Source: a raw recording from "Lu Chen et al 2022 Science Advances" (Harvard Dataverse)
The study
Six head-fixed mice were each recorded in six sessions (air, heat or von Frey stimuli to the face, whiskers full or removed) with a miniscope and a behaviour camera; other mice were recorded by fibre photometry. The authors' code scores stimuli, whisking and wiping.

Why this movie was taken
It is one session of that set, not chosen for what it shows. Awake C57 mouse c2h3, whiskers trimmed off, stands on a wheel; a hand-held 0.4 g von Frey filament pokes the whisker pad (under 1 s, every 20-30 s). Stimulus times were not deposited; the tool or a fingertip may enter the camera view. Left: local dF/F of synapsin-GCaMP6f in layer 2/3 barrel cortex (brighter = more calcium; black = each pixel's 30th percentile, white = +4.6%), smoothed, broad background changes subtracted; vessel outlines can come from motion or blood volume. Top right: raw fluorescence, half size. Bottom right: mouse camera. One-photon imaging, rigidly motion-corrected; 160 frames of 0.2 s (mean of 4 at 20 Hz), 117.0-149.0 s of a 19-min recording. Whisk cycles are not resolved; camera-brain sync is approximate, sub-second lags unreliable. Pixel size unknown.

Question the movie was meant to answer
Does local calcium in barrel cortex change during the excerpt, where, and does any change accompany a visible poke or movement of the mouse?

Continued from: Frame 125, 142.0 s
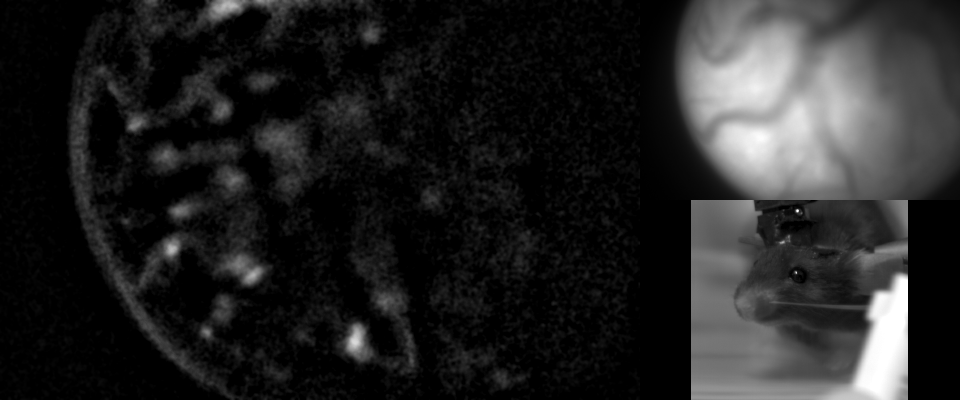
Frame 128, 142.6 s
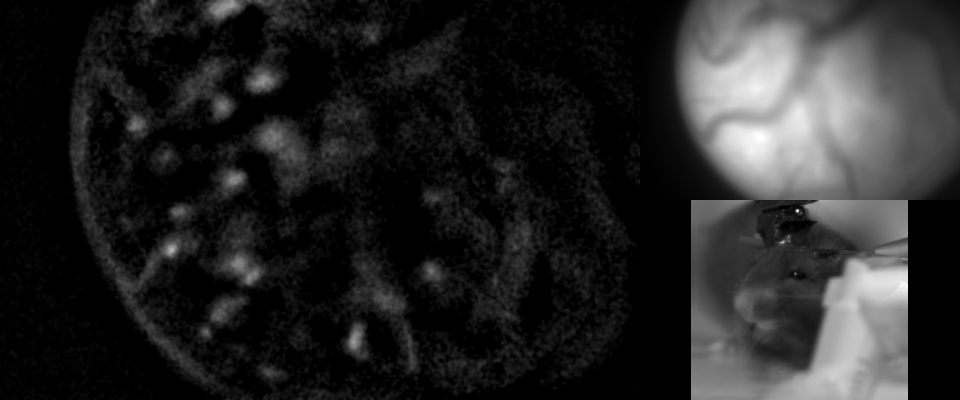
The mouse now flinches at the second poke, as it did at the first. Between 142.2 and 142.4 s the holder thrusts forward, the skin around the pad creases and the eye narrows; by 142.6 s the eye is still partly closed and the trunk has swung behind the fixed head. This fits a trigeminal blink and withdrawal reflex, and firmer contact than before, with no clear wipe.

A few layer 2/3 groups change with it. A focus at the dim half's edge goes from a diffuse patch at 142.2 s to compact and bright at 142.4 s, then dims slightly, making it the best touch candidate of this poke. The same site also appeared at 122.4 s, just after the first poke, but it was brightest about a second later, with the filament gone. The focus below the upper vessel also grows from 142.2 s. Flinch-related input could drive either. Meanwhile the bright survivor of the lower pair fades.

Raw fluorescence jumps by about 4% across the dim half between 142.4 and 142.6 s while the upper bright half stays level, and winding bands appear over that same region. As at the first flinch, this suggests a brief diffuse calcium rise, this time more restricted, though a local brain movement cannot be excluded. The broad central patch, stronger from 142.4 s, remains insecure.

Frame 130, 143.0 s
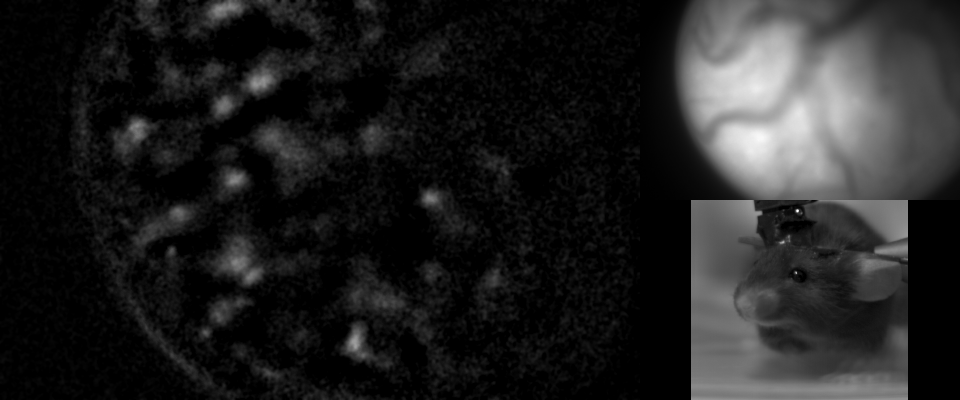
The mouse recovers quickly as the second poke ends: the hand has gone by 142.8 s with the eye still narrowed, and by 143.0 s the eye is wide open and the trunk has swung to the other side. A paw low on the wheel suggests stepping, not wiping.

Layer 2/3 again changes cell by cell. The compact touch candidate at the dim half's edge fades over these 0.4 s, as a brief burst of spiking would. Above it, another focus is faint at 142.6 s and becomes compact and bright by 143.0 s while the surrounding bands disappear, so firing is likely. Late touch-evoked or flinch-related input could drive it. The upper pair and lower-edge focus persist.

The diffuse rise in the dim half loses about half its height by 142.8 s and more by 143.0 s, and the winding bands go with it. That is a faster fall than after the first flinch, so a brief calcium rise, brain movement or both remain possible. One of the margin foci nearly vanishes as a neighbouring vessel streak shifts, making it less secure as firing, and the central patch weakens too.

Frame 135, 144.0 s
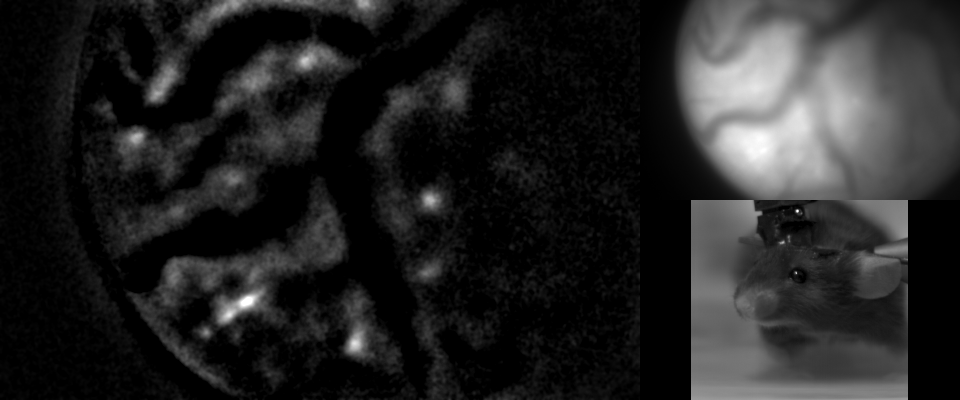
Layer 2/3 cells near the lower edge of the bright half fire strongly about a second after firm contact, with the filament already gone. A compact focus appears at 143.2 s next to a dimmer patch, and both brighten into an elongated pair. The new member is still climbing at 144.0 s, so repeated spiking is likely. Its late, sustained rise fits movement or arousal input better than the brief poke alone, since the mouse keeps shifting its trunk and paws with no wipe, though delayed touch-evoked activity remains possible.

The recently risen focus in the dim half stays compact as the vessels change, strengthening the case for firing there. The lower-edge focus and one near the margin peak around 143.4 s, then dim.

From 143.4 s the vessel tree darkens and widens progressively, probably because blood volume rises after the flinch and movement. Similar darkening occurred without a poke, so it is not touch-specific, and the darkened rim indicates some displacement too. The soft strips between vessels are therefore not secure firing.

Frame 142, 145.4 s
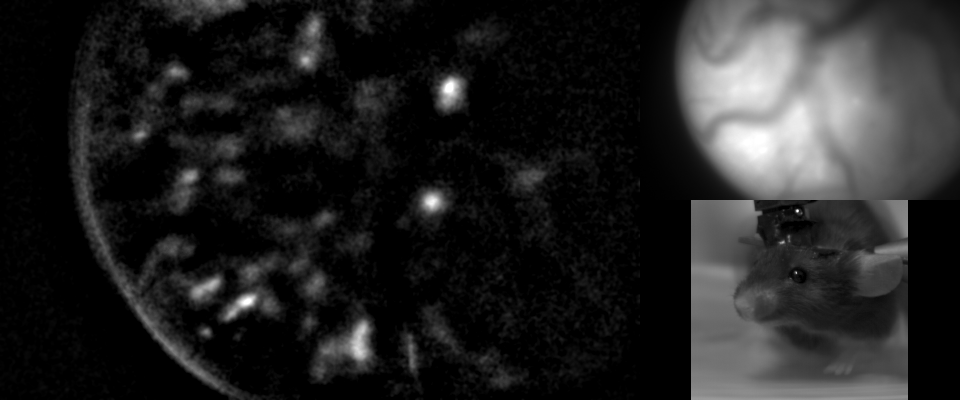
Layer 2/3 firing spreads to a cell or small group in the upper part of the dim half, two to three seconds after the second poke. A diffuse patch there becomes compact by 144.4 s, is bright by 144.8 s and stays strong through 145.4 s, while the focus below it persists. Its sustained rise outlasts the vessel change, so repeated spiking is likely.

In the lower bright half, the elongated pair is brightest from about 144.6 to 145.0 s and then shrinks as spiking probably slows, while a neighbour strengthens by 145.4 s. The lower-edge focus brightens again and broadens, possibly as adjacent cells join. The field-margin site that was active around and after the first poke also begins to brighten by 145.4 s, about three seconds after the second.

With the filament absent, the mouse swings its trunk behind its head at 144.4 s and later sets a paw low on the wheel, without wiping. Movement or arousal could drive these cells, as could ongoing activity.

The dark vessel tree largely disappears by 145.2 s as the rim turns bright. Falling blood volume may contribute, but displacement or focus shift probably does too, so the small spots unmasked between vessels are mostly insecure.

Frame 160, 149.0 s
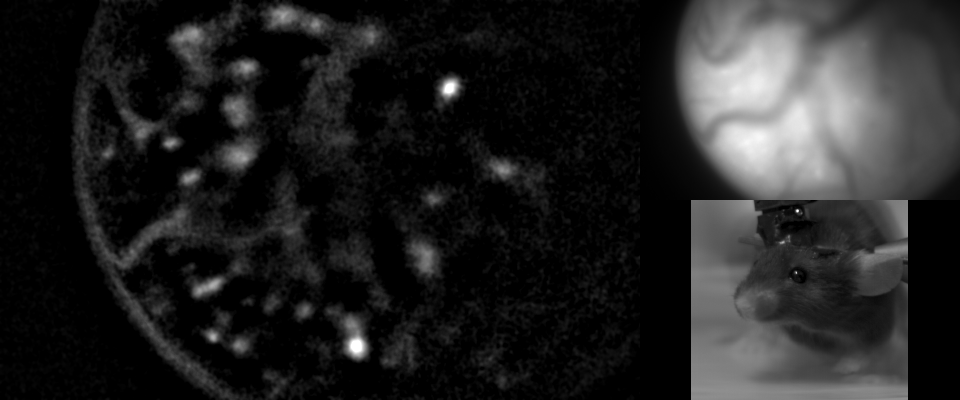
Layer 2/3 firing settles into a few persistent groups four to seven seconds after the poke, with no filament in view. The upper dim-half focus is brightest at about 146.4-147.0 s and still strong but smaller at 149.0 s, probably after repeated spiking, while the one below it weakens by 146.2 s and partly recovers around 147.0 s. The field-margin site that was a touch candidate at the first poke fires strongly, peaking at about 146.2-146.6 s with no contact, and a smaller neighbour joins it. In the lower bright half, one elongated focus peaks around 146.0-146.6 s as its neighbour fades. The broadened lower-edge group resolves into two compact foci by 147.0 s, supporting recruitment of adjacent cells; only one remains strong at 149.0 s.

The mouse keeps stepping, its trunk swinging behind its head at 147.8 s, without wiping. Vessel bands brighten, fade then and return, so displacement and blood volume both remain possible; the new patches along the upper vessels and at the dim half's edge are insecure.

Both pokes accompanied flinches, changes in single groups and abrupt diffuse rises, wide at the first and mainly in the dim half at the second. Similar compact activity without pokes means two trials cannot separate touch from movement or ongoing firing.

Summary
Touch on the whisker pad reaches layer 2/3 barrel cortex through trigeminal, brainstem and thalamic relays, largely via layer 4. Spiking admits calcium, which GCaMP6f reports with a decay of hundreds of milliseconds.

Here, small groups of neurons, possibly single cells, fired in changing combinations throughout, while the mouse stepped almost continuously, resting only at about 130.5-132.7 s. Foci were already active at 117.0 s, before touch. The filament reached the pad at about 121.0-121.4 s and the mouse flinched at 121.6 s. Raw fluorescence then rose abruptly across the field, by about 3% in the upper bright half and 10% in the dim half by 121.8 s, and subsided over one to two seconds. More compact groups became active from 122.2 s, some as late as 123.8-124.6 s. With no filament present, firing shifted among other groups. The second filament crossed the cheek from 140.1 s, probably reached the pad by 141.8-142.0 s, and a flinch followed at 142.2-142.6 s, with a smaller diffuse rise mainly in the dim half at 142.6 s. Several groups then brightened, some at sites also active after the first poke. The vessels darkened and widened about two seconds after each flinch and after stepping resumed, probably as blood volume rose. No clear wipe occurred.

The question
Partly answered. Local calcium clearly changes, mostly as compact foci in the strongly fluorescent half, with some in the dim half. Both pokes coincide with local changes: two foci strengthen at about 120.8-121.6 s, and one at the dim half's edge sharpens at 142.4 s and fades by 143.0 s. The first poke also coincides with the fastest whole-field rise of raw fluorescence in the excerpt, which the background subtraction hides from the local map; the second has a brief dim-half rise. In two other mice of the set, raw fluorescence likewise rises within about a second of both pokes. This could be summed calcium from many cells and their processes, but brain movement and blood absorption are not excluded.

The compact changes are not shown to be touch-evoked. Each of these three candidate sites was brighter at another time without contact (124.8, 123.4 and 123.4 s), comparable foci occur without a poke (126.3, 130.1, 137.3 s), some rise before pad contact (120.4-120.8, 139.7-139.9 s), and the mouse moves during both pokes. In other work, running and whisking without touch raise layer 2/3 barrel cortex activity (PMC6565743). Two pokes with uncertain contact times cannot separate touch, movement and ongoing firing.

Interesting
1. Both flinches came with abrupt, patterned rises in raw fluorescence, whereas resuming stepping after rest (132.9 s) brought no such step. A diffuse response to the poke or startle may lie beneath the sparse foci. Moderate confidence that the rises are real, low that they are purely neuronal. Recording a calcium-independent fluorophore beside GCaMP during many pokes and poke-free startles would test it.

2. Some sites light up repeatedly: the upper focus (117.4, 125.1 s), the field-margin site (121.6, 124.8, 146.4 s) and one at the dim half's edge (123.4, 142.4 s). The same cells may be re-engaged. Moderate confidence, since one-photon blur can merge neighbours; two-photon imaging of identified cells across pokes and rest would test it. The lower-edge focus, active since about 125.9 s while the mouse stepped, stayed very bright at rest (131.5-132.3 s), so its firing need not depend on movement.

3. The three deepest vessel darkenings (123.6, 135.2, 144.2 s) followed a flinch or the return of stepping by about two seconds. Vessels widened as they darkened and narrowed as they brightened, which fits blood volume better than lost focus; in awake mice, locomotion dilates cortical arteries (PMC7556878) and blood absorbs fluorescence (PMC12119086). Moderate confidence from three events. The vessels also brightened during stepping (128.0, 139.7 s), so stillness is not needed. Haemoglobin reflectance imaging during pokes and run onsets would test it.

